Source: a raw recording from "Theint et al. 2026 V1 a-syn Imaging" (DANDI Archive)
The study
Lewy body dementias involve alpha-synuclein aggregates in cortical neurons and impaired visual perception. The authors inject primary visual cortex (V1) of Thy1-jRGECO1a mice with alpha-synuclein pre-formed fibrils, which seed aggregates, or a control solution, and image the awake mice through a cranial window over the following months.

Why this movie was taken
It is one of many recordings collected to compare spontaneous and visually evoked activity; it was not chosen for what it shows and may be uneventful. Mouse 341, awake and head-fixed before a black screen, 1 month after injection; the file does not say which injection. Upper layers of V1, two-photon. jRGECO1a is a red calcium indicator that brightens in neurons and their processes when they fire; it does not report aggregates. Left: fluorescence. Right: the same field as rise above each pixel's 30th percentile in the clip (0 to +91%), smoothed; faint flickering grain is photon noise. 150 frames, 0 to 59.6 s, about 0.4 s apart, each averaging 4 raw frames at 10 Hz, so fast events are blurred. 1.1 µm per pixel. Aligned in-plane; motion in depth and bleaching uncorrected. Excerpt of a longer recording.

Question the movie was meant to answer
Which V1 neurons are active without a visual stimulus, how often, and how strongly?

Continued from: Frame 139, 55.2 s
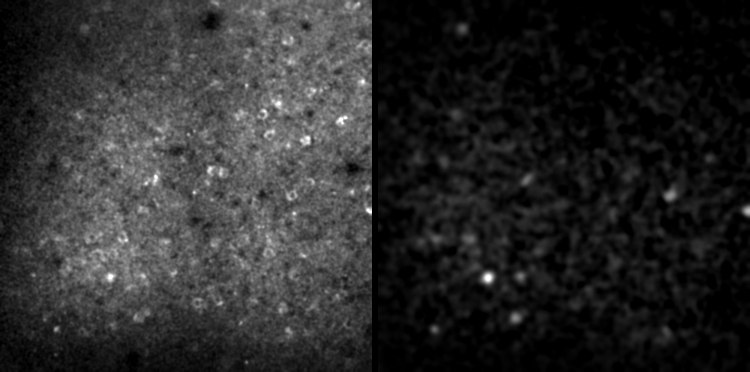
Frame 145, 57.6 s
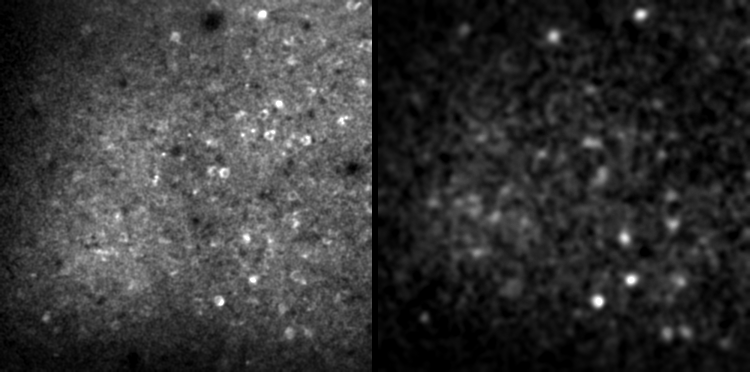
The neurons move from a left-weighted neuropil rise into staggered, longer-lasting bursts, and then shared activity returns. The neuropil peaks at 56.0 s, about 15% above baseline on the left and half that at the upper right, and dims by 56.4 s. A soma left of the upper vessel, raised since 56.0 s, stays raised with fluctuations to 57.6 s, probably from repeated spiking. A lower-left soma saturates at 56.4 s and surges again at 57.2 s.

Two somata below and right of the mid-field pair strengthen over about a second: the lower one is raised first, at 56.4 s, the upper joins at 56.8 s, and both are near the display ceiling at 57.2 s. Neuropil is only modestly raised meanwhile, so cell-specific input probably adds to any shared drive. A soma above the pair peaks more briefly, at 57.2 s.

At 57.6 s the neuropil lifts broadly, by about 8 to 16%, and a low-field soma near the midline and another at the upper margin surge. The low soma was already raised at 55.6 and 56.0 s, so a real burst is plausible there. The pair's right-hand cell rises modestly.

The compact lower-left soma falls from near saturation to 30% at 55.6 s and to baseline by 56.4 s, the course expected of calcium clearance.

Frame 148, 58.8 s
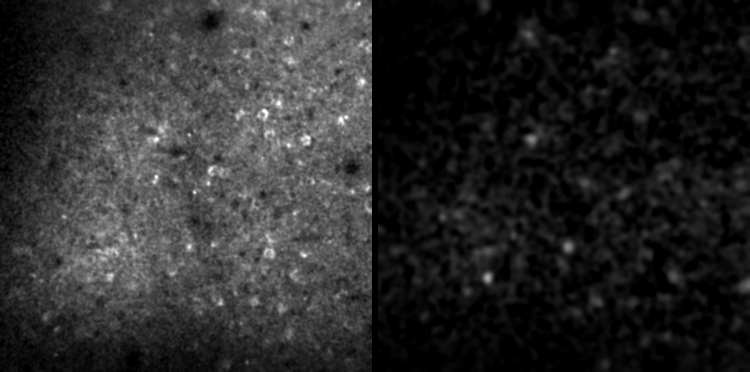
The network's shared rise wanes over about 1.2 s rather than within one frame, and the field ends with few active neurons. Neuropil dims stepwise to a few percent above baseline by 58.8 s, probably as common synaptic drive falls. The low-field soma near the midline stays saturated through 58.0 s, is still about two-thirds raised at 58.4 s and falls to about a quarter at 58.8 s, so it probably keeps spiking before its calcium is cleared.

The mid-field pair's right-hand cell peaks at 58.0 s, is about 30% raised at 58.4 s and is a plain resting ring by 58.8 s, a brief, later burst. An elongated low-right source is active from 57.6 to 58.4 s.

Two somata between the pair and the low-field cell drop together at 58.0 s yet return, weaker, at 58.4 s. They may have paused and fired again, or a small local depth shift may have hidden their signals for one frame. The low-field cell, the pair and the upper-right rings hold their place throughout, so a large shift is unlikely.

At 58.8 s three compact sources, at lower left, left of centre and near the midline, are modestly raised. These are probably separate cell-specific events as the shared drive fades.

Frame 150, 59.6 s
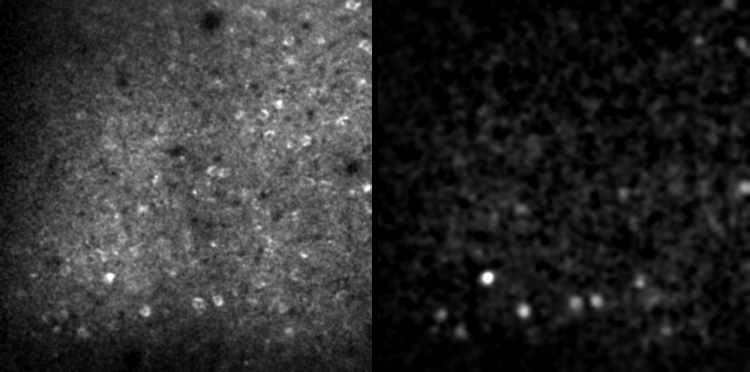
A few neurons low in the field end the quiet with strong, separate bursts, while shared drive stays weak. The compact lower-left soma, about half raised at 58.8 s, saturates at 59.2 s and remains so at 59.6 s in the same place. Because it was already active and holds its position, continued spiking or a large burst is the best reading. The other two compact sources are gone by 59.2 s.

A low-field soma near the midline also saturates at 59.2 s, then is a weaker ring at about half that signal with its nucleus visible, as expected from a burst and calcium clearance. Its ring is always faint at rest, so its sudden appearance does not by itself mean that it entered the plane.

By 59.6 s its right-hand neighbour and several other low somata are raised, with neuropil only about 4 to 9% above baseline. However, the tissue's fine texture weakens at 59.2 and 59.6 s as the low-right ring fades, so the brain has probably moved and a depth shift may create part of this apparent recruitment.

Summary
Upper-layer V1 neurons, probably mostly pyramidal cells, combine recurrent, thalamic and arousal-related inputs. jRGECO1a reports the calcium that follows their spikes. Firing was sparse and staggered: typically about three somata at a time stood more than 30% above the surrounding neuropil, and eleven at most (10.0 s). Lulls came near 3.6-5.6, 18.4-19.2, 26.0, 30.0, 33.6, 38.4 and 48.8-49.6 s, some broken by single cells. Between lulls, neuropil rose by roughly 10-20% across the field (strongest at 9.6-10.0, 35.6, 46.8, 54.4 and 57.6 s), probably from shared drive, while only some somata burst strongly. Other bursts came with quiet neuropil, as at 28.8, 34.0, 38.0 and 49.6 s, which favours cell-specific input. The best-supported events were in rings that stayed in place, such as the upper-right cell at 32.8 s, which faded close to baseline over about 0.8 s as calcium cleared. The movie closed with separate low-field bursts. Depth motion was clearest at 46.8 and 59.2 s and possible at 19.6 s; elsewhere the fine texture of the tissue held, and most collapses within one frame fit the 0.1-0.2 s half-decay reported for this indicator in Thy1 mice (PMC6181368).

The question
Partly answered. Scattered excitatory-looking neurons across the field are active without a visual stimulus, usually one to five at once and almost none in lulls (19.2 s). Rates differ: the right-hand cell of the mid-field pair and one low-field soma each rose about nine times in the minute, whereas of roughly 85 sources that passed 40% above their surroundings, 40 did so once and 16 twice. Strong bursts exceeded the +91% display ceiling (9.6, 32.8, 35.6, 37.6 and 49.6 s), so their true size is unknown; others were far weaker. Spike rates are not possible, because 0.4 s sampling merges spikes and a few frames moved in depth. No alpha-synuclein effect can be inferred from one mouse whose injection is unknown.

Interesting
1. Neighbouring somata often fire apart. The mid-field pair almost never rose together: the left cell saturated alone at 49.6 s, and the right cell burst repeatedly before 23 s while its partner stayed weak. Of two low neighbours the right one was active at 0.0 s, the left at 35.6 s and both at 59.6 s. This could mean distinct inputs or tuning. Fairly sure of the pattern; test by mapping each cell's visual tuning.

2. Neuropil waxes and wanes over about a second, and more somata are active when it is high, yet which cells burst differs each time. It may track arousal or cortical state, with local input selecting the cells. Vessel interiors changed proportionally less than tissue, which suits calcium rather than illumination. Unsure of the cause. Test with pupil, running and local field potential recordings plus a calcium-independent reference fluorophore.

3. A low-field ring and the branch above it brightened together at 19.6, 35.6 and 47.2 s, and the branch faded faster each time. This could be a dendrite clearing calcium faster than its soma. Low confidence: the ring also saturated without the branch's main arm (20.0, 20.8, 46.8 and 59.2 s), and the branch appeared near frames where the fine texture shifted, so it may belong to another cell entering the plane. Test with a z-stack tracing the branch and fast imaging of both.

